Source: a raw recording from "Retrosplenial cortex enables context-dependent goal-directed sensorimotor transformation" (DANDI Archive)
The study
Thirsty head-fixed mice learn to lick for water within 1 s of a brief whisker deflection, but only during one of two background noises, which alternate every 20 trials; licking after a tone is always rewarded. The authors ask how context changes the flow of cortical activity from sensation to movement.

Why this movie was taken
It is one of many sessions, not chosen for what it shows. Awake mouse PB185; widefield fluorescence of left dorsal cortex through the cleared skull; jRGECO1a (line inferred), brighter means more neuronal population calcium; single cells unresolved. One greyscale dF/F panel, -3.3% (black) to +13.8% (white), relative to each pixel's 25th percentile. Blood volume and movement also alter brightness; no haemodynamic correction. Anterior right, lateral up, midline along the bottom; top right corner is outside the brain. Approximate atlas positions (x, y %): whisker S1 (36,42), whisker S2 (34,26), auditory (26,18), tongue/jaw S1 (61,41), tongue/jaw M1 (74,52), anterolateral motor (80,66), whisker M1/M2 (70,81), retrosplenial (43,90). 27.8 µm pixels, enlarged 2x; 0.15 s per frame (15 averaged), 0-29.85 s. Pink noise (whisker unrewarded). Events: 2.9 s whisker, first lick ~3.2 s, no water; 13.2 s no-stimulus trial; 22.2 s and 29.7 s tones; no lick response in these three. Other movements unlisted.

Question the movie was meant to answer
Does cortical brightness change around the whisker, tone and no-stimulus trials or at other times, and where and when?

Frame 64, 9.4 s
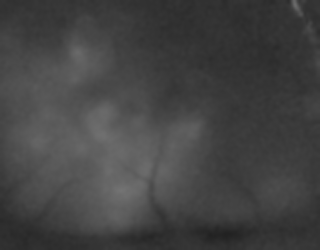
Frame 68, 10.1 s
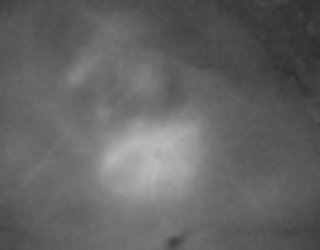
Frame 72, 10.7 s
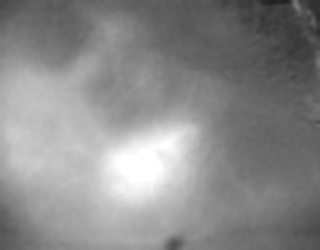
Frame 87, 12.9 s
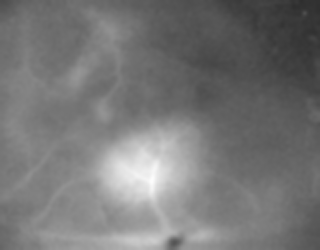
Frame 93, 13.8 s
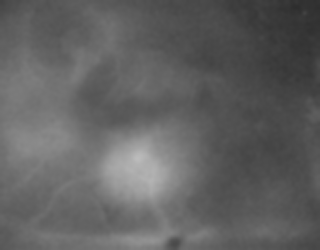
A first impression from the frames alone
Recurrent all-together silence of the licking network, with fast rebounds. Seen: at 8.6, 20.1 and 26.7 s connected orofacial sensory and motor areas drop together to or below the display floor, as an elongated two-lobed territory at 20.1 s and a wider one at 26.7 s. Tongue/jaw S1 later rebounds (9.0, 21.3, 27.0 s). Vessels do not darken with the 20.1 s dip, and a tdTomato mouse shows no such local dips. Known: orofacial cortex can be suppressed after a whisker stimulus to withhold premature licks (PMC8285666). Here no stimulus precedes the dips. Inference: the same brake may be used spontaneously, for example at the end of a lick bout, or the areas may simply lose feedback when the mouth stills.

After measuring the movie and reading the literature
Mouth-area cortex briefly dims with no stimulus
In one awake mouse, the cortex linked to tongue and jaw repeatedly dims together for a fraction of a second with no stimulus; other cortical areas also dim at times, so it is probably ordinary resting flicker rather than a brake on licking, but the cause was not tested.

What cannot be tested comes first: licks outside trials, jaw movement, pupil and electrical activity are not available, so cause, drowsiness and true neuronal silence are untested.

The dimming itself is seen. In the main movie, tongue/jaw S1, tongue/jaw M1 and anterolateral motor cortex are jointly below -1% in 7 episodes, including the three the reader listed. At 20.1 and 26.7 s the change takes one or two 150 ms frames and vein contrast is normal; at 20.25 s a neighbouring S1 patch brightens beside the dark band. The 8.55 s dip is mixed: the whole field falls and the vein darkens. The only tdTomato mouse shows two joint falls, both whole-field; local dips flagged there lie along the skull edge. Baseline subtraction cannot create the dips, but the display floor hides their depth and averaging hides their fast shape.

The event is mostly a property of one mouse: 18 of 19 joint episodes are from PB185, one from PB174 and none from PB173.

Is it special to the licking network? Evidence is divided. In the four non-laser calcium movies 51 of 67 local dips are elsewhere, and posterior cortex dips in 4 of 4. Peaks are about as common as dips in the main movie (8 and 7 orofacial). Against this, orofacial is the largest class in the main movie (7 of 17), and in 10 of 19 joint episodes none of the five other sampled areas is low. The unit therefore often dims alone.

Is it a licking brake? The task requires at least 2 s without licking before each trial. Five of 12 episodes in the two non-laser PB185 movies fall there, against 3.2 expected by time, so these do not end an ongoing lick bout. The other seven, including all three cited by the reader, could follow licks. Passive loss of movement remains open: tjS1 was above its median shortly before 6 of 7 main episodes, a biased but compatible measure.

I favour spontaneous, area-bounded low-activity episodes of waking cortex (about 60%, inferred). In PB174 a dip spreads over most of the field and posterior cortex recovers first, resembling a slow wave.

The source paper averages stimulus-locked and quiet-window activity; passages I read do not describe these dips. The nearest result by territory is cue-evoked suppression in PMC8285666; by kind, local slow waves in resting wakefulness noted in PMC5401891. What remains new is a single-trial example without a listed stimulus, mainly in one mouse.

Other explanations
1. Licking brake, spontaneous or at bout end (first reader): about 8%. Needed test, alignment to every lick and jaw movement, cannot be run. Partial test: at least 2 s without licking precede each trial. In the two non-laser PB185 movies 5 of 12 episodes lie in these windows (1.05, 29.4, 29.7 s; 1.95, 17.7-17.85 s), where about 3.2 are expected by time alone. So these 5 do not end a lick bout in progress; no depletion in lick-free time. AGAINST THIS READING OF MINE: 7 of 12, including all three dips the reader cited (8.55, 20.1 and 26.7 s), lie outside, so preceding licks are not excluded there. A brake used without any movement is not excluded by lick data at all.
2. Passive loss of orofacial movement or feedback: about 17%. FOR: in 6 of 7 main episodes tjS1 exceeded its median of 1.4% within the previous 4 frames (maxima 1.3-5.5%), though a maximum of 4 frames is biased upwards. AGAINST: other territories dip too. Untestable without jaw video.
3. Haemodynamic, motion, focus or light change: about 10% for 20.1/26.7 s, a clear contributor at 8.55 s. AGAINST: 150 ms steps, areal borders, normal vein contrast, opposite-sign neighbour; no local dip in the tongue/jaw boxes of the tdTomato mouse. FOR: the detector does flag local dips in tdTomato, 3 with the 27-frame window, 2 falling in my orofacial bounding box; a check places these at the bright skull-edge band (x 78-83%, y 33-42%). One control mouse only.
4. Clipping and zero level exaggerate 'silence': certain contributor, does not make the dips.

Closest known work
All opened by keyword passages, not in full.
Nearest by territory: PMC8285666, same lab, wide-field calcium: orofacial sensorimotor cortex transiently suppressed after a whisker cue in a delay task, contributing to withholding licks. Same territory and sign. Differs: cue-locked, learned, averaged.
Nearest by kind: PMC5401891: its introduction states that slow waves with silent and active states occur in resting wakefulness and can be locally restricted; own data are voltage waves during recovery from anaesthesia.
PMC10015011: many local voltage wave patterns in awake mice; no area-bounded dips described in what I read.
PMC4686423: thalamic reticular stimulation induces local slow waves with OFF periods in awake mice; cites spontaneous local sleep.
PMC9722264: slow-wave state with silent periods, said to occur locally and in awake rest; slow-wave state induced by anaesthesia.
PMC9876570: voltage deactivation around awake ripples, strongest in retrosplenial cortex.
PMC5328594: spontaneous motifs in quiet awake mice, spike-triggered.
Left as new: single unaveraged examples of the tongue/jaw S1-M1-ALM band dimming together without a listed stimulus, essentially in one mouse.

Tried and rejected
Splice or single-frame glitch: rejected, neighbours change oppositely and shapes differ. Vein darkening as general cause: holds at 8.55 s, not 20.1 or 26.7 s. Could processing make it? Subtracting each pixel's 25th percentile adds a constant and cannot create a time-varying dip, but sets the zero and floor; 15-frame averaging blurs events shorter than 0.15 s and many dips last one frame, so raw 10 ms shape is unknown; 0.8 px smoothing and tissue scatter widen patches; a 30 s excerpt cannot give a rate for the mouse. The running median affects only the detector, and counts shift with its length (orofacial 7, 7, 5); the joint-episode count uses no median. Edge pixels flagged outside the brain were ignored. Literature searches for local spontaneous OFF states found no report of this exact event, which is not proof of absence.

